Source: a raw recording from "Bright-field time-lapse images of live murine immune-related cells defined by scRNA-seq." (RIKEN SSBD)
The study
The depositors filmed single live mouse cells, then isolated each with an automated cell picker and profiled it by single-cell RNA sequencing, which gave its type. One set covers three cell lines (T cell, leukemia, hematopoietic progenitor), the other primary blood CD4+ T, CD8+ T and B cells.

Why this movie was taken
It is one of many recordings pairing a cell's appearance over time with its sequenced identity; it was not chosen for any event and may be uneventful. This cell was typed as the leukemia line; the three lines were apparently imaged as a mixture (inferred from the file name). Greyscale bright field, Nikon Ti2-E inverted microscope, 20x objective, one focal plane, no fluorescent marker: brightness is optical contrast and depends on focus. Single panel, 30 frames, 1 min apart, 0 to 29 min. The field is 32 x 32 µm, enlarged 4x to 0.08 µm per pixel, with fixed contrast and no frames dropped or averaged. The crop appears re-centred on the cell in each frame (inferred), so travel across the dish cannot be read. No treatment or control is recorded; medium, temperature and substrate are unknown. No structures are labelled.

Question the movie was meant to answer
What do the shape, outline and internal texture of this cell look like over 29 minutes, and do they change?

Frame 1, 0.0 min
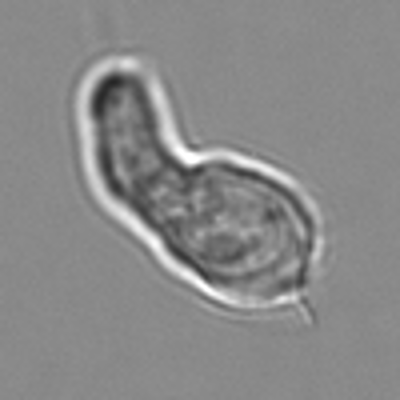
The subject is a single mouse leukemia cell, later typed by single-cell RNA sequencing and here left to behave without any recorded stimulus. In blood-lineage cells generally, shape is set by a thin actomyosin cortex under the membrane: actin polymerisation or cortical pressure pushes out protrusions, while myosin II contraction squeezes and retracts other regions. The nucleus, the largest and stiffest organelle, fills much of the cell and limits how it can deform. The recording asks whether this architecture changes over 29 minutes.

The cell is already strongly polarised rather than round. A body about 13 µm long carries a blunt, bent arm roughly 10 µm long and 4–5 µm wide. The oval, rimmed region in the body is probably the nucleus, with its darker patch possibly a nucleolus or dense chromatin; granular cytoplasm, presumably organelle-rich, gathers where arm meets body. The continuous outline gives no sign of blebbing or lysis.

Faint paired lines run from the arm's tip to the edge of the field, as an out-of-focus retraction fibre would. They suggest that the arm is a trailing uropod, like the handle of a leukemic "hand-mirror" cell. The thin process at the body's opposite end could then be a fold of frontal membrane, or a second fibre. One frame cannot settle the direction, nor show whether the arm is extending.

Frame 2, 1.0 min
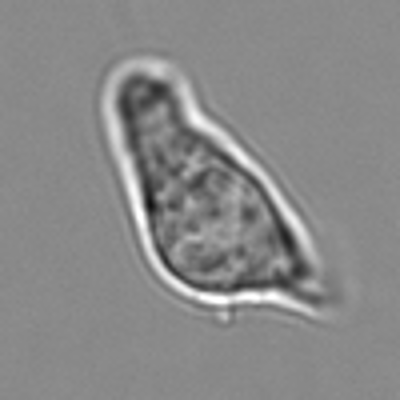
The cell rebuilds its outline within one minute, so its cortex is actively remodelling. The neck between arm and body opens out as the bend straightens, and the distinct arm shortens from about 10 µm to a blunt knob of 4–5 µm. Because the cell's overall length hardly changes, the arm has probably been absorbed into a widening body, through cortical contraction, forward flow of cytoplasm and nucleus, or both.

At the opposite end, the body now draws out into a tapered wedge with a faint, thin margin. This could be a new actin-driven lamella, which would make that end the front. A weaker trace of the lines behind the knob agrees with the arm being a uropod, although a stretched, still-attached tail could look similar to the wedge. The fine process is no longer at that corner; a short nub on the body's underside may be its remnant or a separate projection.

The nuclear rim is harder to trace among coarser granules, through either rearrangement or a focus shift.

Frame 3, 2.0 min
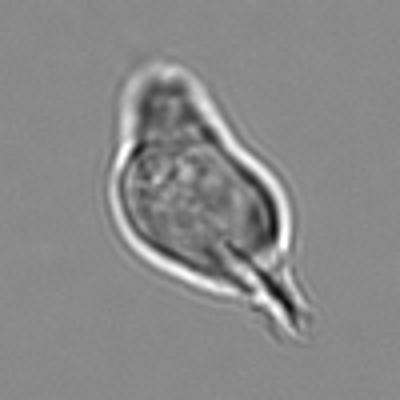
The cell pulls in the broad wedge at its narrow end while the main body becomes rounder, as expected if cortical tension is gathering the cytoplasm into a compact shape. The wedge is replaced by a narrow, ridged process extending about 5 µm beyond the body, with frayed side strands. Its dark ridges continue several micrometres inside the body outline, so the process probably joins the upper or lower surface as folded membrane. A frontal sheet that has collapsed is a likely source: in crawling HL-60 leukemia cells most such sheets end as a tangle of filopodium-like lines (PMC5614560). A stretched, still-attached tail remains possible.

At the opposite end, the knob persists as a broad, smooth dome, set off from the body by a shallow neck. It has not clearly advanced, and a faint line still leaves its tip, so a uropod fits better than a pressure-driven front. Granules now cluster in the body near this neck, while the rest looks finer and more even; the nucleus may lie there, though focus also affects this texture.

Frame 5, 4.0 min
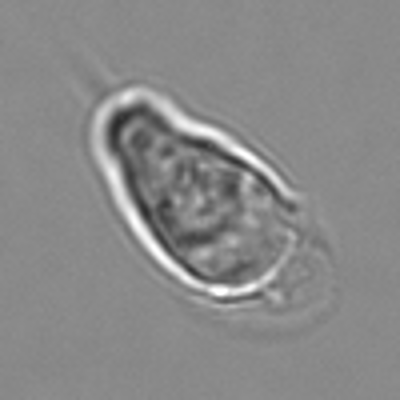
The cell now looks like a polarised migrating leukocyte, with its broad end probably leading and the knob trailing as a uropod. The narrow ridged process is gone by 3 min, replaced by a wide, uneven edge with small projections and a faint margin. By 4 min a very thin, faintly textured sheet reaches about 4 µm beyond the body. Such a flat sheet suggests a lamellipodium, which Arp2/3-branched actin typically drives in other leukocytes. In HL-60 leukemia cells such frontal sheets last only about a minute (PMC5614560), so the sheet at 4 min is probably a new one rather than the 2 min ridges reopened.

The knob sharpens at 3 min, then merges into a tapered rear aligned with the sheet. The lines trailing from its tip are clearest at 4 min, probably a retraction fibre, consistent with actomyosin squeezing the rear forward. Re-centring hides actual travel.

Inside, a coarse granular zone edged by a dark arc sits mid-cell behind smoother cytoplasm; it may include the nucleus, but focus could contribute.

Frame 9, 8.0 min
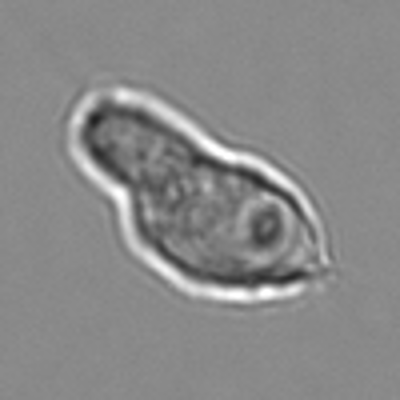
The cell keeps its long axis but renews its leading edge every minute. The thin sheet shifts toward one flank at 5 min beside a ridged spike, is largely withdrawn by 6 min, reappears as a broad, folded ruffle at 7 min, and collapses to a short point by 8 min. Repeated actin-driven protrusion would produce this cycle; weak adhesion need not be the cause, since HL-60 leukemia cells build sheets that last about a minute with or without a supporting surface (PMC5614560).

The opposite end lengthens into a blunt arm about 8 µm long, with granular cytoplasm at a deepening waist. Cortical contraction there probably squeezes contents between the two compartments. Faint lines still trail from this end at 6 and 8 min, so an enlarging uropod is more likely than a competing front.

Near the ruffling end, a rimmed oval appears at 6 min and looks rounder and more compact by 8 min. It could be a macropinosome, a fluid-filled vacuole made when ruffles close, though no closure is seen; a surface fold or nuclear feature in changing focus remains possible.

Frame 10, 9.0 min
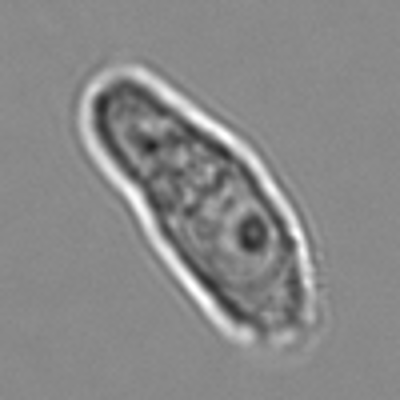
The cell relaxes its waist and becomes a more continuous cylinder, so the tight constriction at 8 min was transient. The neck widens from roughly 7 to 9 µm while the body narrows and the whole cell lengthens slightly. Contraction has probably shifted from the neck to the flanks of the body, pushing cytoplasm along the axis. Coarse granules and one dark particle now appear inside the arm, which fits such flow, although focus could also reveal them.

At the opposite end, the short point gives way to a broad, ragged edge with a faint, thin sheet reaching about 2 µm beyond it. This renewed lamella-like protrusion again favours that end as the front.

The ringed body persists as a darker, more compact ring, now farther behind the tip, probably because the front extended past it. Its persistence argues against a passing surface fold. A vacuole remains plausible, but the faint larger contour around it could be the nuclear edge, making it a nucleolus, or merely diffraction.

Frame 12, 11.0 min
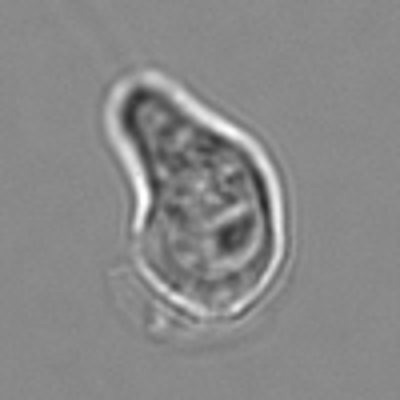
The cell shortens and broadens, then renews its lamella from a reoriented front. Most of this happens by 10 min: the cylinder gives way to a body about 12 µm wide with a narrow knob behind it, reversing the elongation seen at 9 min. Contraction around the rear has probably pushed cytoplasm forward. The ragged front also swings toward one flank. By 11 min, the body's shoulder has rounded off and a thin, partly folded sheet curves around the front, reaching about 2–4 µm beyond it, probably through local actin assembly that is steering the cell.

The lines behind the knob stand out at 10 min and remain traceable, though fainter, at 11 min, again favouring a trailing uropod over a competing front.

The ringed body elongates, then becomes a dark wedge beside a straight bright band. A tense, round vacuole is therefore less likely. Because it lies within a larger curved contour that may be the nuclear edge, a nucleolus beside a nuclear fold is plausible, although a deformable vacuole or changing focus could also explain it.

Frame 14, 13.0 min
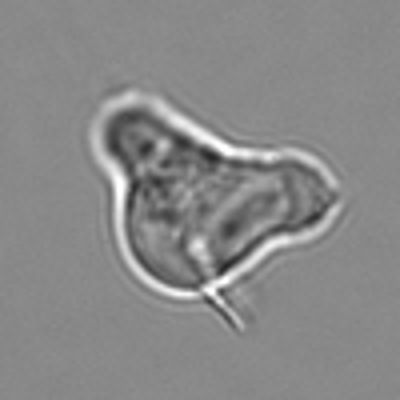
The cell collapses its lamella and then splits its front, a steering pattern seen in other amoeboid leukocytes when protrusions compete. By 12 min the sheet has folded back into bright ridges with frayed ends on both flanks, while the body rounds up ahead of a tapered rear. Within the next minute the front becomes two lobes: a smooth, rounded bulge and a pointed lobe about 6 µm wide, reaching sharply to one flank. Cortical contraction probably drives cytoplasm into both, perhaps with actin assembly at the pointed tip; neither has yet won.

Between the lobes projects a straight process about 4 µm long, whose bright base continues inside the outline. It resembles the ridged process at 2 min and is probably ruffle membrane gathered into a fold.

The granular knob persists, so the rear is more stable than the front. The compact dark body is now a streak aligned with the pointed lobe, suggesting that the nucleus is being stretched into it. Such elongation makes a simple nucleolus less convincing; a nuclear groove or a deformable vacuole would also fit.

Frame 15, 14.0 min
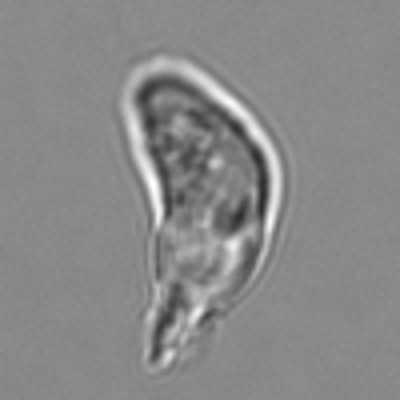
The cell resolves its split front into one axis within a minute. The pointed side lobe is gone, the rounded bulge no longer stands apart, and the cell is now a curved, tapering body about 24 µm long. The new front lies on the side of the bulge and the straight process, well away from the pointed lobe, so the bulge may have won; re-centring and turning of the cell prevent an exact match. Contraction probably emptied the side lobe while actin assembly extended the new front.

The front third has a much weaker edge halo than the rear, as expected if it has flattened into a thin lamella. It ends in a ridged process about 6–7 µm long with a faint sheet along one flank, probably ruffled membrane.

The rear knob has merged into a broad, granule-filled dome without a neck, so my view of the rear as stable in shape was too strong; its granular content persists. The dark streak is compact again, beside a bright fold. Any nuclear stretching into the lost lobe was therefore brief, while a deformable vacuole or nuclear groove remains possible.

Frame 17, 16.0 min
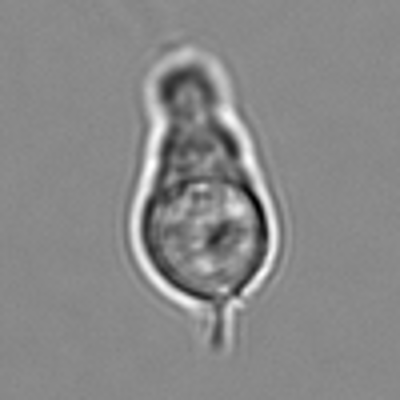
The cell withdraws its flattened front and rounds up around what is probably its nucleus. By 15 min the thin front third has collapsed to a ridged stump at one corner, with only a faint remnant of sheet beyond the smooth edge. By 16 min a single straight process about 3–4 µm long remains, now near the midline. Loss of actin support, followed by cortical tension, would explain this rounding.

The rear narrows again into a knob about 5 µm wide, so contraction probably also drives cytoplasm forward. Its softened outline suggests that it has lifted out of focus, as uropods often do.

A sharp circular contour about 10 µm across now fills the front, with granules packed behind it. This nucleus-forward, organelles-behind layout is typical of migrating leukocytes, although the contour could partly be the rounded body's edge. The dark streak lies within it, favouring a nucleolus or nuclear groove over my earlier vacuole idea.

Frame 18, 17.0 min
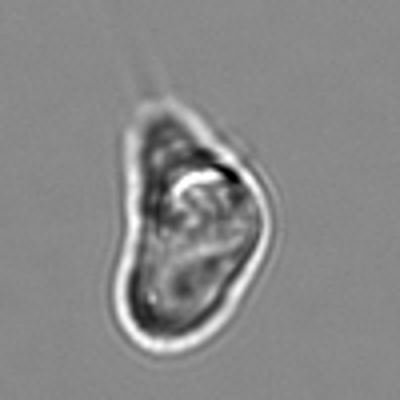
The cell breaks out of its rounded state by pushing a broad, blunt lobe from the front, while the rear knob widens into a cone. The body shortens only slightly, to about 19 µm, so cytoplasm and perhaps the nucleus have probably been redistributed along the axis. The lobe has a smooth, strongly refracting margin with no thin sheet or ridged process, which suggests a thick protrusion driven largely by cortical pressure rather than another flat lamella, although a cortical actin contribution cannot be seen.

The paired, blurred lines behind the cone are now easy to see and run toward the edge of the field, probably a retraction fibre out of focus, again supporting this end as the rear.

Mid-cell, the circular contour gives way to an intense bright arc with a dark cap, probably a steep nuclear edge or a surface fold. Ahead of it, a pale band borders a dark patch inside the lobe, the same pairing seen at 10–15 min, so the compact dark body has probably been carried forward. If it belongs to the nucleus, the nucleus may be shifting into the lobe, but the contour's rapid loss makes my nuclear outline at 16 min less secure.

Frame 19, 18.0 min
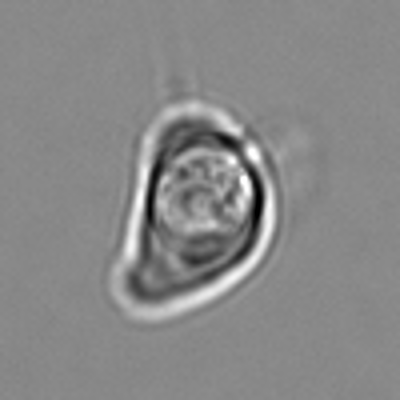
The cell abandons its broad front lobe and gathers into a shorter, compact body, so the pressure-driven advance at 17 min stalled within a minute. Length falls from about 20 to 17 µm, and the lobe shrinks to a blunt, skewed corner at one side of the front, while the rear cone rounds into a dome. Cortical tension has probably drawn contents back from both ends, making the middle thicker. The faint paired lines still trail from the dome, so the rear marker outlasts the change of shape.

Mid-cell, the bright arc is replaced by a sharply rimmed, granular disc about 7–8 µm across, inside a larger contour with a dark crescent on its forward side. The disc may be the nucleus, rounding as the cell relaxes, with its mottling from chromatin or nucleoli. However, organelles packed in a thick dome, or a focus shift, could look similar. Either way, the arc was probably one edge of this body, not evidence of a nucleus folding into the lobe.

A faint blur beside the rear flank could be an out-of-focus membrane fold.

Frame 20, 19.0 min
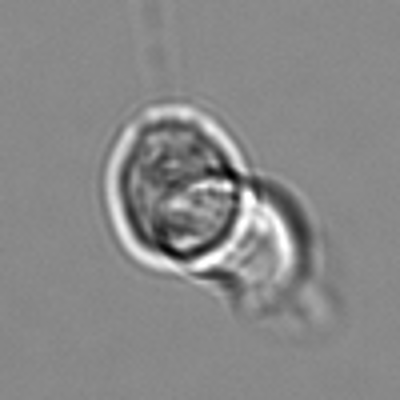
The cell abandons its skewed front corner and pushes out a large lobe from the flank, so the retraction at 18 min preceded a change of direction. The faint blur seen beside that flank at 18 min may have been its first, out-of-focus sign. The main compartment is now a rounded oval about 11 by 13 µm, and the lobe reaches roughly 7–8 µm beyond it to a frayed, blurred edge. Contraction probably drove cytoplasm through a weakened patch of cortex, with the fringe possibly an actin ruffle. The lobe's reversed edge contrast suggests that it lies at a different height, tipped up or down from the body. The body's rim continues between the two, so an overlapping second cell cannot be excluded.

The paired lines still leave the opposite end, out of focus, and run more than 7 µm to the edge of the field, so any lengthening of this probable retraction fibre cannot be measured.

The granular disc is gone, replaced by a bright curved band bordering finer texture near the lobe. The nucleus may be deforming toward it, but rotation or defocus could look the same.

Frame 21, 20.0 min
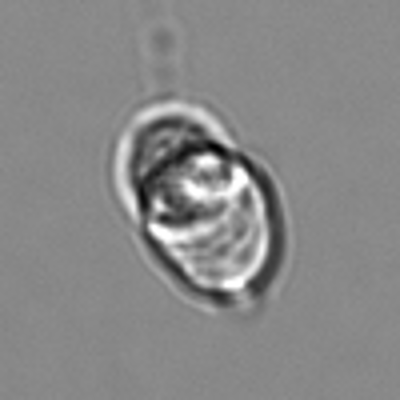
The cell's flank lobe takes over as the main compartment, so the change of direction at 19 min becomes a reorganisation of the whole body. The lobe is now about 10 by 13 µm, while the old body shrinks to a cap about 8 µm wide. Rear contraction may have driven contents into the lobe. However, the projected area falls by roughly a tenth and the usual bright halo is nearly lost around much of the outline, so the cell is probably also tipping out of the focal plane, which would exaggerate the transfer. The reciprocal change makes my overlapping second cell unlikely.

The lobe's frayed fringe has shrunk to a faint blur at its tip, leaving a smooth margin that suggests pressure-driven expansion more than ruffling.

Intense bright and dark bands cross behind the lobe's centre, possibly the nucleus or folded surface being carried forward; finer curved ridges ahead could be membrane wrinkles or cytoplasmic structure.

The trailing strand now shows blurred swellings, as retraction fibres can when they lose tension, and still marks the rear.

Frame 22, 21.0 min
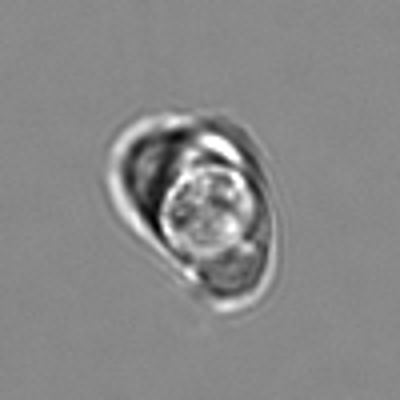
The cell settles back into one compact body, about 11 by 16 µm, with a continuous outline; a dark and bright stripe still separates the rear cap from the rest inside it. The front tip again has the same edge contrast as the rear, so the two ends probably lie at similar heights, although the halo remains weaker than usual. The apparent transfer of contents at 20 min was therefore probably exaggerated by tilt, and a second overlapping cell is now very unlikely.

A sharply rimmed, mottled disc about 7.5 µm across now lies mid-cell. It matches the disc at 18 min in size and texture. A stiff nucleus could return to a round outline like this, its dark patches being nucleoli or dense chromatin. But both discs appear when the cell is compact, so a thick dome of packed organelles acting as a lens fits as well.

Ahead of it, a smooth, finely textured lobe about 5 µm wide is set off by a notch on one flank, probably nucleus-free cytoplasm under cortical pressure. The trailing strand has faded almost into the background; it may have detached, been drawn in or left focus, so the rear loses its best marker for now.

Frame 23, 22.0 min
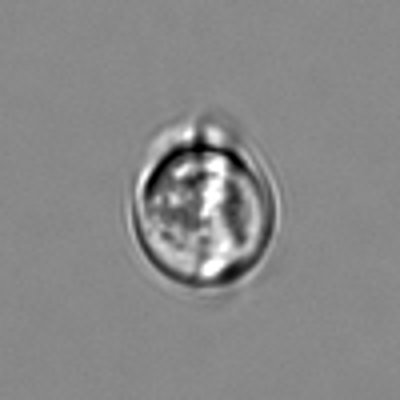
The cell pulls in its lobes and becomes an almost circular body about 11–11.5 µm across, its most complete rounding so far. Uniform cortical tension, probably with weakened adhesion, would draw the contents together like this. The projected area falls by about 15% within this minute, the last step of a decline of roughly one third since 19 min. That is too fast for likely volume loss. The cell has probably become taller or tipped onto its end, and the almost complete loss of its bright edge halo also points to a change of height. The continuous edge gives no sign of lysis.

The nucleus-free lobe is gone. At the opposite end, the presumed rear, a pale cap about 2 µm high remains, split by a dark cleft. It could be folded surplus membrane or a collapsed uropod lying at another height.

The mottled disc has been replaced by a bright, irregular band along the cell beside a dark stripe, with granules packed on the other side. This could be a nuclear groove or a surface fold seen in a thicker cell, so the disc's nuclear identity is again less secure. Mitotic rounding is possible, but neither chromosomes nor a furrow indenting both flanks is visible, and earlier roundings soon reversed.

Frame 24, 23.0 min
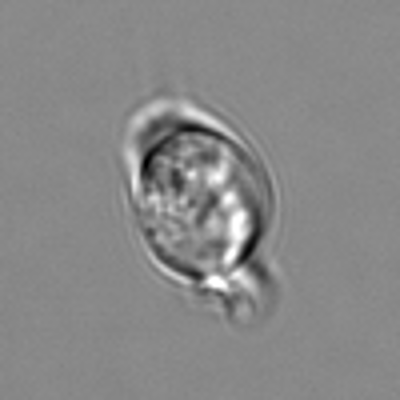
The cell breaks its symmetry again, so the rounding at 22 min was a brief pause and mitotic rounding is now unlikely. The near-circle becomes an oval about 10 by 15 µm, regaining about 17% of projected area, too quickly for growth; the cell has probably flattened or begun to tip back over as cortical tension became uneven. Its edge halo is still largely missing, so it has not yet returned to its usual height.

Both ends change. At the presumed front, the cell pushes out a narrow, knotted process about 4 µm long, with a bright base and a blurred, ring-like tip, perhaps folded ruffle membrane or a small bleb lifted out of focus. At the opposite end, the cleft cap becomes a smooth, broader crescent. Faint paired lines again trail from this crescent, so it is probably the uropod spreading out again, and the front–rear axis has survived the rounding.

The bright band breaks up and lies closer to one flank, leaving mottled granules across the body. A surface fold relaxing as the cell spreads fits this better than a fixed nuclear groove, though rotation could do the same.

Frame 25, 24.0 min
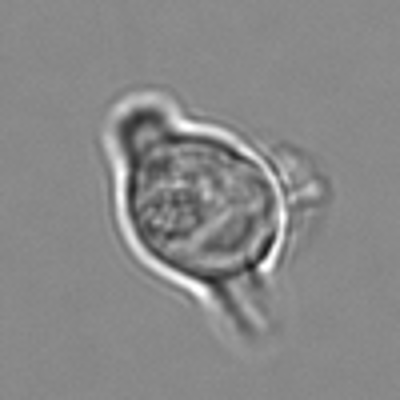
The cell spreads and restores a full front–rear layout, its projected area rising by about a third within the minute and its edge halo returning, as expected if it has settled back onto its side. The smooth crescent has narrowed into a rounded knob about 5 µm wide behind a shallow neck, much like the earlier uropod, probably because cortical contraction is pinching that end while the body broadens to roughly 12 µm. Faint lines still trail beyond the knob.

At the opposite end, the knotted process is replaced by a straighter, ridged one about 4–5 µm long, and a separate frayed tuft reaches about 3–4 µm from the neighbouring flank. Both resemble the folded ruffles seen before at the front, so actin-driven protrusion is probably restarting at two competing sites. The tuft could instead be a surface fold newly brought into focus.

Inside, the intense band has gone, as expected for a relaxing surface fold. Granules cluster on the opposite flank, while a straight ridge borders a smoother, lens-shaped area near the front. This could be part of the nucleus, but the altered edge contrast suggests a height or focus change.

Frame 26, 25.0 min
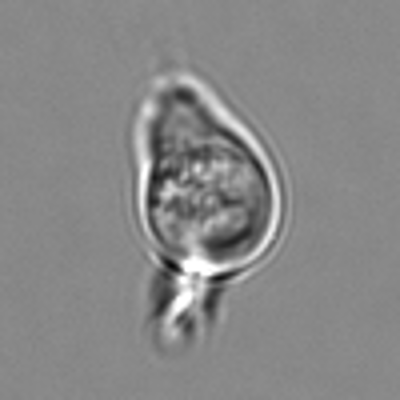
The cell resolves its two competing protrusions into one, so front and rear again lie on a single axis. The flank tuft is gone, while the ridged process directly opposite the knob has become a broader, forked bundle about 6 µm long and 5 µm wide. The lost tuft may have been retracted or swept into this bundle. Its very bright base suggests thick, folded membrane converging there rather than a flat lamella. Several frontal sheets collapsing together could make it, as happens in HL-60 leukemia cells (PMC5614560), so little adhesion need not be the reason.

The body narrows from about 12 to 11 µm, and the rear knob widens into a cone with its neck almost erased. Cortical contraction has probably shifted from the neck to the flanks, as at 9 and 17 min. A faint pair of lines beyond the cone's tip is probably the retraction fibre.

Coarse granules now spread across mid-cell, and a dark arc about 4 µm long replaces the straight ridge near the front. It may be a nuclear edge, but the ridge's loss within a minute also fits a surface fold or rotation.

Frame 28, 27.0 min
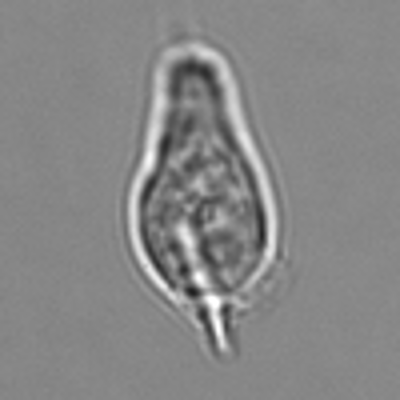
The cell stretches along its front–rear axis and re-forms its arm-like rear. The body, without the front process, lengthens from about 16.5 to 19 µm by 26 min and 20.5 µm by 27 min, with little change in maximum width. The rear cone first swells into a broad, bent lobe notched on one flank, then narrows into a straight arm 5–6 µm wide. Cortical contraction has probably spread from one flank to both, squeezing granular cytoplasm forward. Faint paired lines again trail from the tip, probably retraction fibres, supporting this end as the rear.

At the front, the forked bundle condenses into a single straight process about 4 µm long. By 27 min its bright ridge continues roughly 6 µm inside the outline, so it is probably a ruffle fold running along the upper or lower surface. A faint sheet reaches about 2 µm beyond one neighbouring flank, suggesting renewed lamella formation.

A curved line bordering smoother texture near the front at 26 min is gone by 27 min; it could be an indented nuclear edge or another transient fold.

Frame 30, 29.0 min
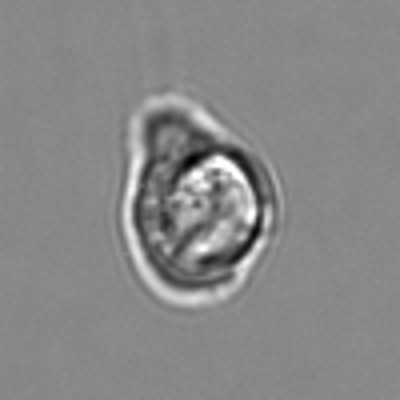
The cell retracts both ends and rounds up once more, ending the recording in another contraction. By 28 min the rear arm shortens to a blurred knob, the body widens to about 12 µm, and the front process shrinks to a short, frayed wedge that swings toward one flank. By 29 min the process and sheet are gone, leaving a smooth front and a body about 16 µm long, with projected area about a fifth below that at 27 min. Faint trailing lines still mark the rear, now a skewed cone.

A bright, dark-rimmed dome about 7 by 9 µm suddenly appears at one flank. It resembles the rimmed discs at 18 and 21 min, which also appeared in a shortened, compact cell. A thick part of the contracted cell bulging to another height and refracting like a lens would explain all three; a rounded nucleus or large vacuole is possible.

Over 29 minutes, shape and texture changed continually, while trailing lines kept marking the same end as the rear: repeated amoeboid polarisation without division or visible lysis. The nucleus was never securely identified.

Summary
This single leukemia-line cell behaves like a polarised amoeboid leukocyte that keeps rebuilding its front. In such cells, actin assembly and cortical pressure generally drive protrusion while myosin II contracts the rear; neither was labelled here. At 0 min the cell has a body and a bent arm. Faint lines beyond the arm's tip suggest that the arm is already a uropod, and that the fine process opposite is a frontal fold rather than a retraction fibre. The front then cycles through thin sheets (4, 9 and 11 min), gathered ridges, two competing lobes (13 min) and a blunt, probably pressure-driven lobe (17 min). A large flank lobe forms and is absorbed at 19–21 min, partly exaggerated by tilt. The cell becomes almost circular at 22 min, restores a full front–rear layout by 24 min, stretches to 27 min and contracts again by 29 min, with a refractile dome at one flank. It neither divides nor visibly lyses.

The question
The movie answers the shape question clearly and the texture question only partly. Shape changes throughout: arm and body at 0 min, a continuous cylinder at 9 min, a lobe and cone at 17 min, a near-circle at 22 min and a compact, skewed body at 29 min. Texture changes too, from scattered granules and a small dark ring (9 min) to a bright arc (17 min), an irregular band (22 min) and a mottled dome (29 min). The strongest internal contrast comes mostly when the cell is compact or tipped (19–23 and 29 min). With one focal plane and no label, organelle movement cannot be separated from tilt, thickness, surface folding or focus. The nucleus is not securely identified, and re-centring hides migration.

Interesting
First, the rear is more persistent than the front: trailing lines mark the same end in roughly two thirds of the frames, from 0 to 29 min and on both sides of the rounding, while protrusions rarely last two minutes. Frontal sheets in HL-60 leukemia cells also last about a minute (PMC5614560), and in T cells a stable uropod can set the axis of migration (PMC2808253). The rear may therefore store polarity while short-lived sheets search. I am fairly confident of the pattern, less of the mechanism; a second leukemia-line cell in the set shows similar lines, another none. Imaging actin and myosin II with and without microtubule disruption, in fixed coordinates, would test this.

Second, projected area falls by roughly one third between 19 and 22 min and recovers by 24 min, while the edge halo fades and returns. This favours the cell lifting or tipping onto its end, with cortical contraction probably adding to it. Volumetric membrane imaging with and without myosin inhibition would separate them.

Third, a compact dark body is traceable from about 6 to 17 min, as a ring, wedge and streak, always in the front half. It could be a macropinosome, which would imply fluid uptake, or a nucleolus or nuclear groove. My confidence is low. Fluorescent dextran with a DNA dye would distinguish uptake from nuclear structure.

